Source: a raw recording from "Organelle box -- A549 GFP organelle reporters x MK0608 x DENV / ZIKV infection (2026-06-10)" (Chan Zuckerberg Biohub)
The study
Live A549 human lung adenocarcinoma cells, each well carrying one GFP organelle marker and one mCherry virus reporter, are imaged with or without dengue or Zika virus, and with MK-0608 (an inhibitor of viral genome replication) or its solvent DMSO.

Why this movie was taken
It is one field of many in a systematic collection, not chosen for what it shows. This is well C3: dengue virus plus DMSO, no antiviral. Top left: GFP-G3BP1, a stress granule marker (maximum projection, which may not span the whole cell depth). Top right: label-free phase, one plane. Bottom left: mCherry pAL40, a dengue infection sensor; from general knowledge, not the record, such sensors are anchored in the endoplasmic reticulum and designed to enter the nucleus when cut by the viral protease. Bottom right: merge, GFP green, mCherry magenta. Spinning-disk confocal, 0.352 µm per pixel. Three frames, at 0, 6 and 12 h after the first; filming began a few hours after virus addition, dose not given. Later frames, with no cells in focus, were cut. Gamma 0.7, fixed contrast; bright parts can saturate. Bleaching, drift and focus are uncorrected. Cells can move, divide or detach unseen between frames.

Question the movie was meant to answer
Do the distributions of G3BP1 and the sensor, and the cells' appearance, change over 12 h with dengue virus and no antiviral, and in which cells?

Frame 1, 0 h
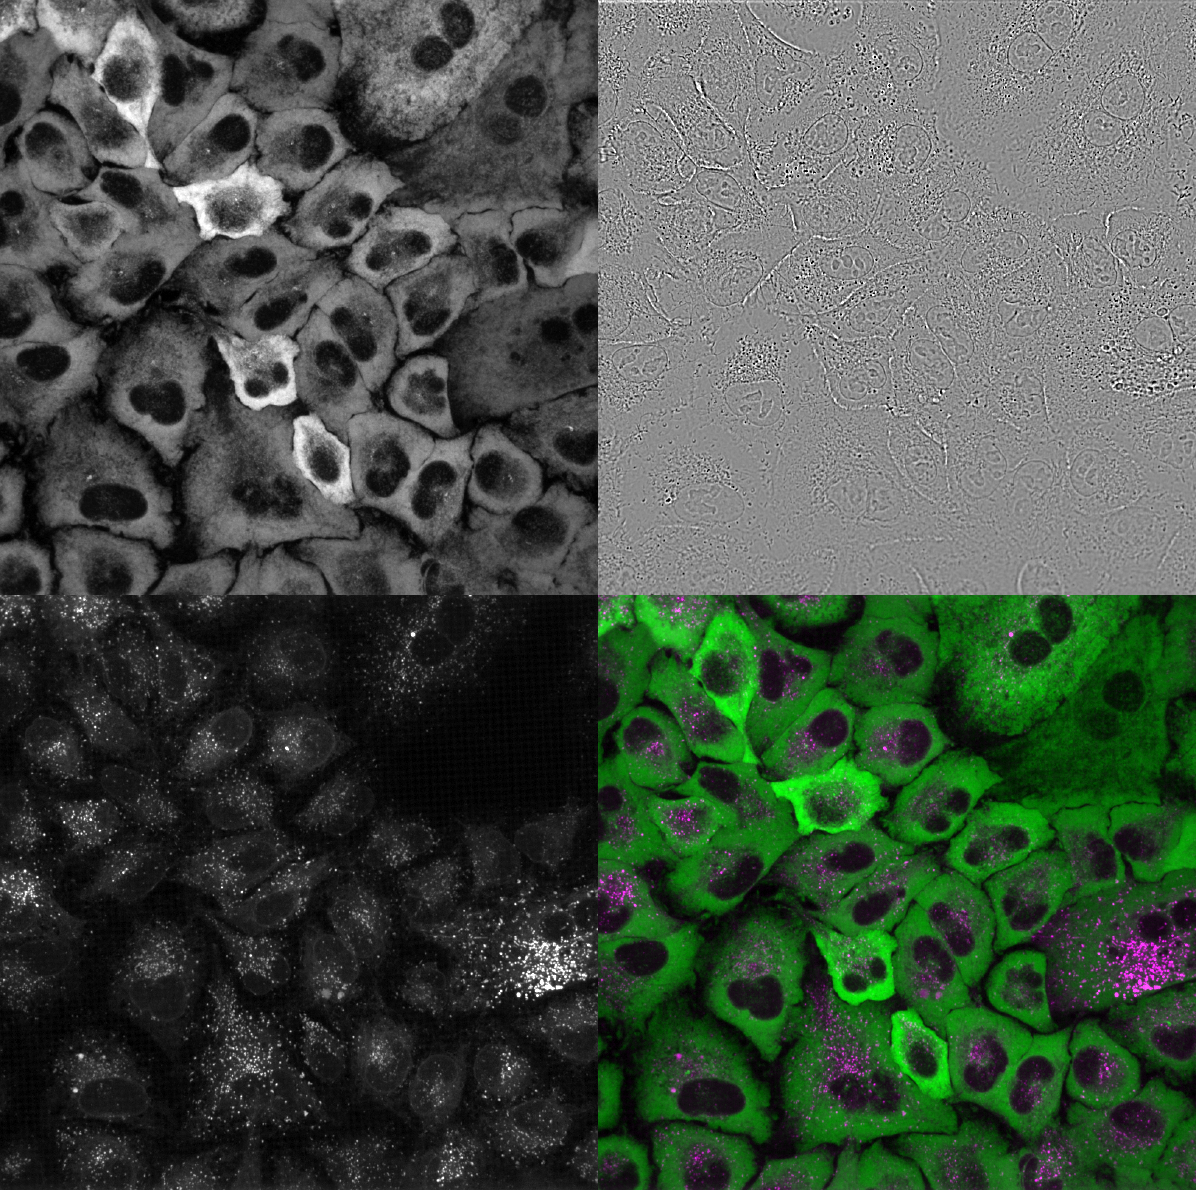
These A549 cells form a nearly confluent epithelial sheet, and dengue virus was added to it a few hours ago. G3BP1 is a cytoplasmic RNA-binding protein. When translation initiation stalls, it condenses with untranslated mRNA into stress granules. Dengue translates its genome at the ER, where its NS2B-NS3 protease cuts the viral polyprotein. A sensor of this type should be cut by the same protease, sending mCherry into the nucleus (a comparable ER-anchored reporter works this way, PMC9640912). In other work, dengue often suppresses stress granules (PMC5225315), so infection need not produce them. Without antiviral, replication is free to proceed.

At present, the cells show neither response clearly. G3BP1 is spread through the cytoplasm and largely excluded from nuclei, with only a few tiny specks, so most of it is uncondensed; uninfected wells look the same. A few compact cells are much brighter, probably from higher expression or greater thickness. The sensor faintly outlines some nuclei, fitting an ER pool, but nuclear interiors are no brighter than the cytoplasm around them. Much of its signal sits in perinuclear puncta, perhaps mCherry accumulating in lysosomes. One broad cell holds especially dense puncta, where phase shows coarse granules, while another large flat cell, a row of compact cells away, has almost no sensor signal and so could not report infection. Several cells have two or lobed nuclei. Dark nuclei do not exclude early infection, because protease may still be scarce.

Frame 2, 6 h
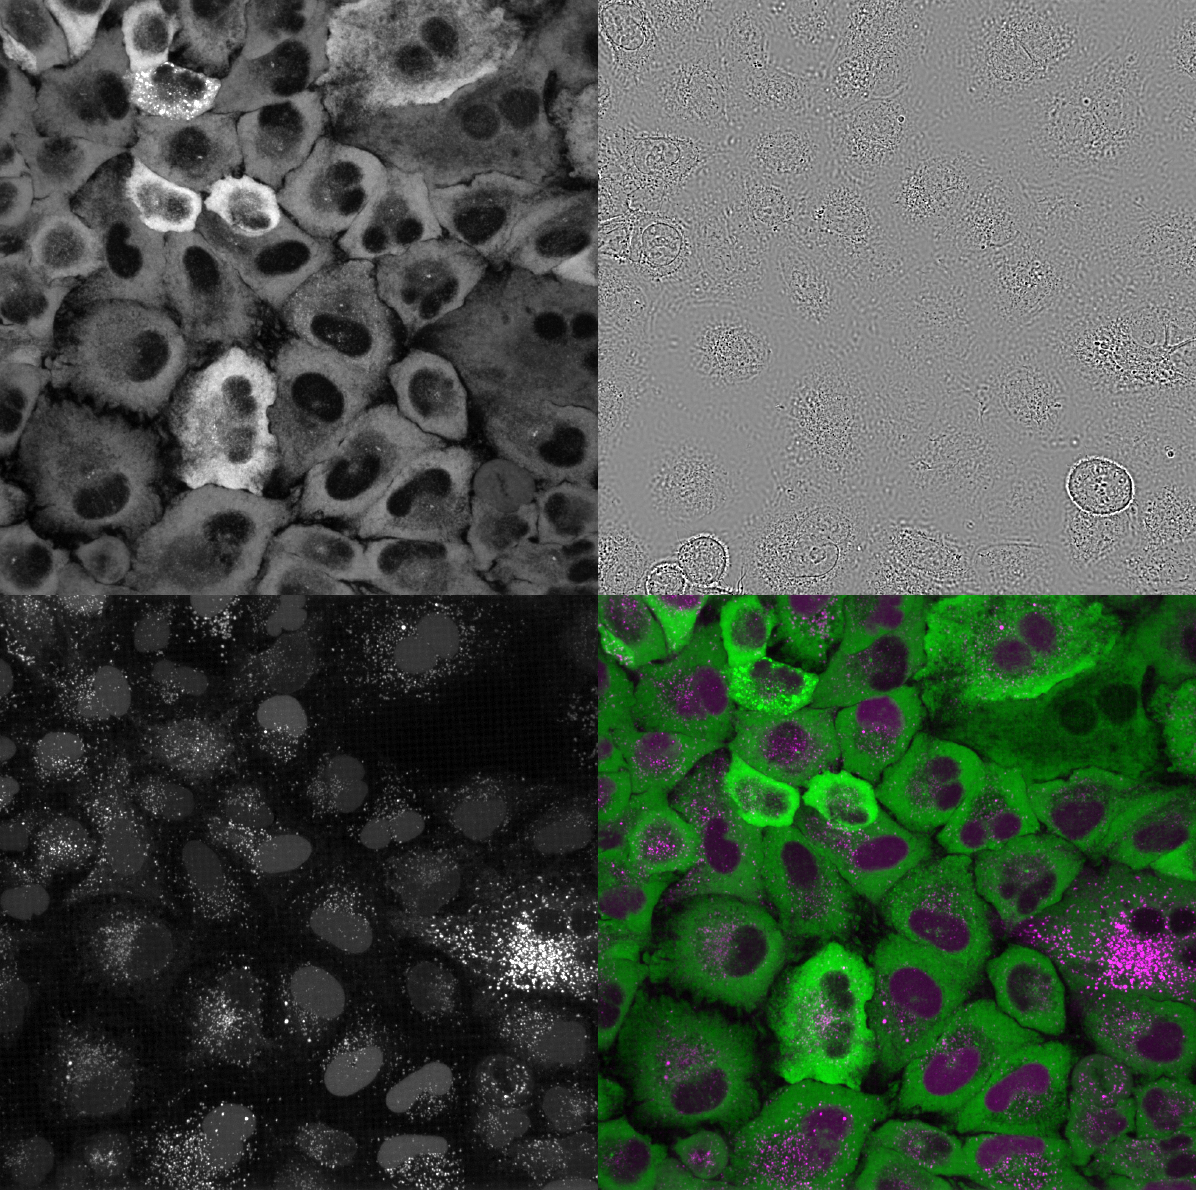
Dengue protease has probably now become active in most of this sheet: the sensor's mCherry fills many nuclei that were dark six hours ago, and in those cells the faint nuclear rims have given way to even nuclear signal. This fits cleavage from the ER followed by nuclear import. Spontaneous sensor leakage is an unlikely cause, because in uninfected wells of the same dataset nuclei stay as dim as the cytoplasm for 18 h. The large binucleate cell beside the sensor-poor flat cell, recognisable in both frames, has made the switch. Nuclear levels vary, perhaps with sensor expression or infection timing. Several cells lag, including a broad binucleate cell rich in G3BP1. The puncta-rich cell also keeps dark nuclei, so its puncta do not report cleavage.

G3BP1 stays diffuse in nearly all these cells, consistent with infection without stress granules. One strongly expressing cell now holds many bright cytoplasmic foci, probably stress granules; its lobed nucleus contains sensor, but less than many others do. High G3BP1 can itself promote condensation, but equally bright neighbours lack such foci. A few cells have rounded up; one has a thin, plate-like gap in G3BP1, suggesting metaphase.

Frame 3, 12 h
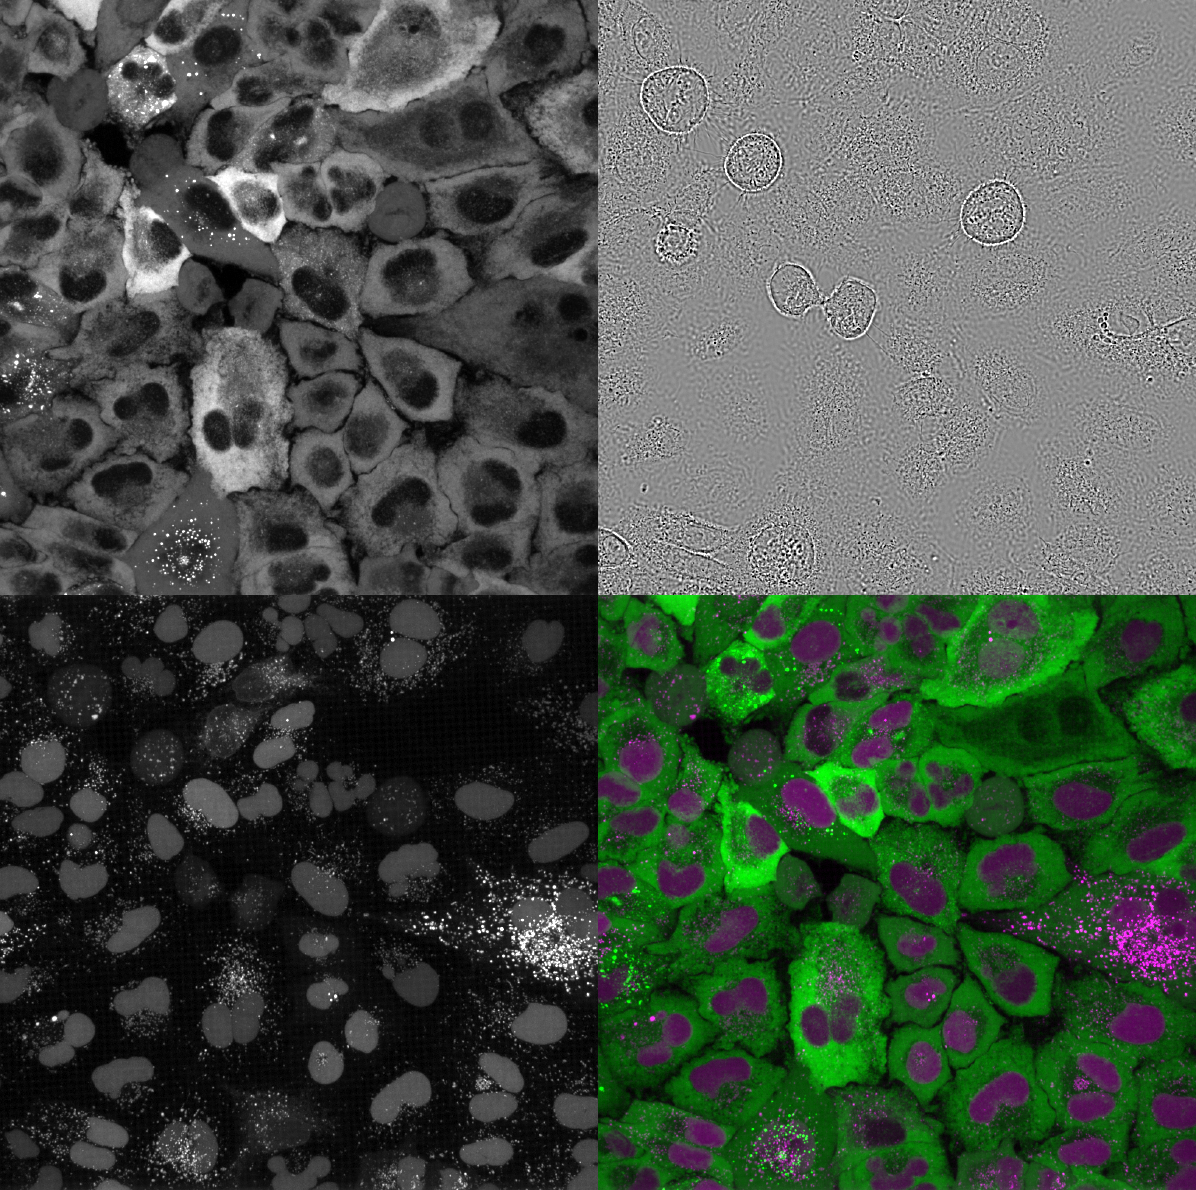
Most of these cells now carry more cleaved sensor, consistent with dengue protease continuing to accumulate: filled nuclei are nearly twice as bright as at 6 h, and the broad binucleate cell rich in G3BP1 has joined them. So has the puncta-rich cell, whose formerly dark nuclei now stand out as evenly filled beside the glare of its puncta. The flat sensor-poor cell still cannot report, and a few others keep a faint reticular sensor pool, so cleavage is incomplete there.

Stress granules have probably formed in several more cells scattered singly through the sheet, and a compact cell in the place of the 6 h granule cell, with a similarly lobed nucleus, still holds them. Around the foci the new cells' cytoplasmic G3BP1 is strikingly smooth. Each granule-bearing cell whose nucleus is in view has sensor inside it, most strongly in one wedged between two compact bright cells. Uninfected wells show no such cells at this time, so the granules probably belong to the infection, although most sensor-positive cells keep G3BP1 diffuse. Viral RNA sensing by PKR could be stalling translation in this minority, but nothing here reports it.

Division continues: one rounded cell has a plate-like G3BP1 gap, and a rounded pair joined by a narrow waist suggests cytokinesis. Rounded cells show sensor throughout, as expected once the nuclear envelope opens, so their diffuse signal does not mean absence of cleavage.

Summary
Dengue translates its genome at the ER, where its protease probably cuts the mCherry sensor and releases it to the nucleus. G3BP1 condenses into stress granules when translation initiation stalls.

At 0 h, the A549 cells kept nuclei dark for sensor, with faint rims and perinuclear puncta, and G3BP1 was diffuse. By 6 h, many nuclei had filled with mCherry, probably because protease was active, while one strongly G3BP1-expressing cell held many foci. By 12 h, filled nuclei were nearly twice as bright and little rim signal remained outside a few cells, so most of the mobile sensor had probably been cut. The broad, G3BP1-rich binucleate cell and the puncta-rich cell both switched between 6 and 12 h.

About half a dozen or slightly more cells then held G3BP1 foci, most in unusually smooth cytoplasm, and every one whose nucleus could be seen was sensor-positive. Most sensor-positive cells nevertheless kept G3BP1 diffuse, so apparent infection seems to permit stress granules without usually producing them. Some cells rounded up, and a few appeared to be dividing.

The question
Yes, both distributions changed. The sensor moved into the nuclei of most cells, clearest between 0 and 6 h and stronger at 12 h. Only the sensor-poor flat cell could not report, and a few cells lagged. G3BP1 condensed in one obvious cell at 6 h and about six or seven at 12 h, a small minority, all apparently infected.

Comparison wells of the dataset support dengue as the cause. In two uninfected DMSO fields and one uninfected MK-0608 field, nuclei showed no comparable filling and no granule-rich cells appeared between 6 and 18 h. In one dengue field with MK-0608, many nuclei did fill, but mostly at 12 to 18 h, and no cells rich in granules had formed by 12 h. Another field of the dengue DMSO well repeated both changes. Each condition is only a few fields, so effect sizes are uncertain.

Rounded cells became more evident at 6 and 12 h, some of them probably mitotic; rounded cells also occur without virus. Phase focus shifted, so finer changes in appearance are unreliable. No widespread cell death is visible.

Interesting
First, most nuclei switched within the same six hours, suggesting that nearly every cell was infected early. In other work a comparable sensor began entering nuclei about 8 h after dengue infection (PMC9640912), which fits. The later filling with MK-0608 suggests that genome replication speeds protease build-up, while translation of incoming genomes or incomplete inhibition could explain what remains. Viral RNA staining and frequent imaging at several doses would tell.

Second, granules arose only in sensor-positive cells, yet in few of them. In Huh7 cells, dengue was reported to repress stress granules without raising eIF2α phosphorylation, although rare, oscillating granules had also been seen (PMC5225315). These cells may be a minority in which that repression fails or comes late, or frames six hours apart may catch only some of a brief, recurring response. The link with infection is fairly clear, the cause a guess. Staining phospho-eIF2α, poly(A) RNA and double-stranded RNA, and knocking out PKR, would test it; a compact cell with foci at 6 h may persist to 12 h, so frequent imaging could measure granule lifetime.

Third, some cells at 12 h have clusters of several small, sensor-filled nuclei, suggesting failed or faulty division. Lobed and multiple nuclei already existed at 0 h and are common in uninfected wells, so dengue need not be responsible. Tracking histone-labelled cells with and without virus would tell.

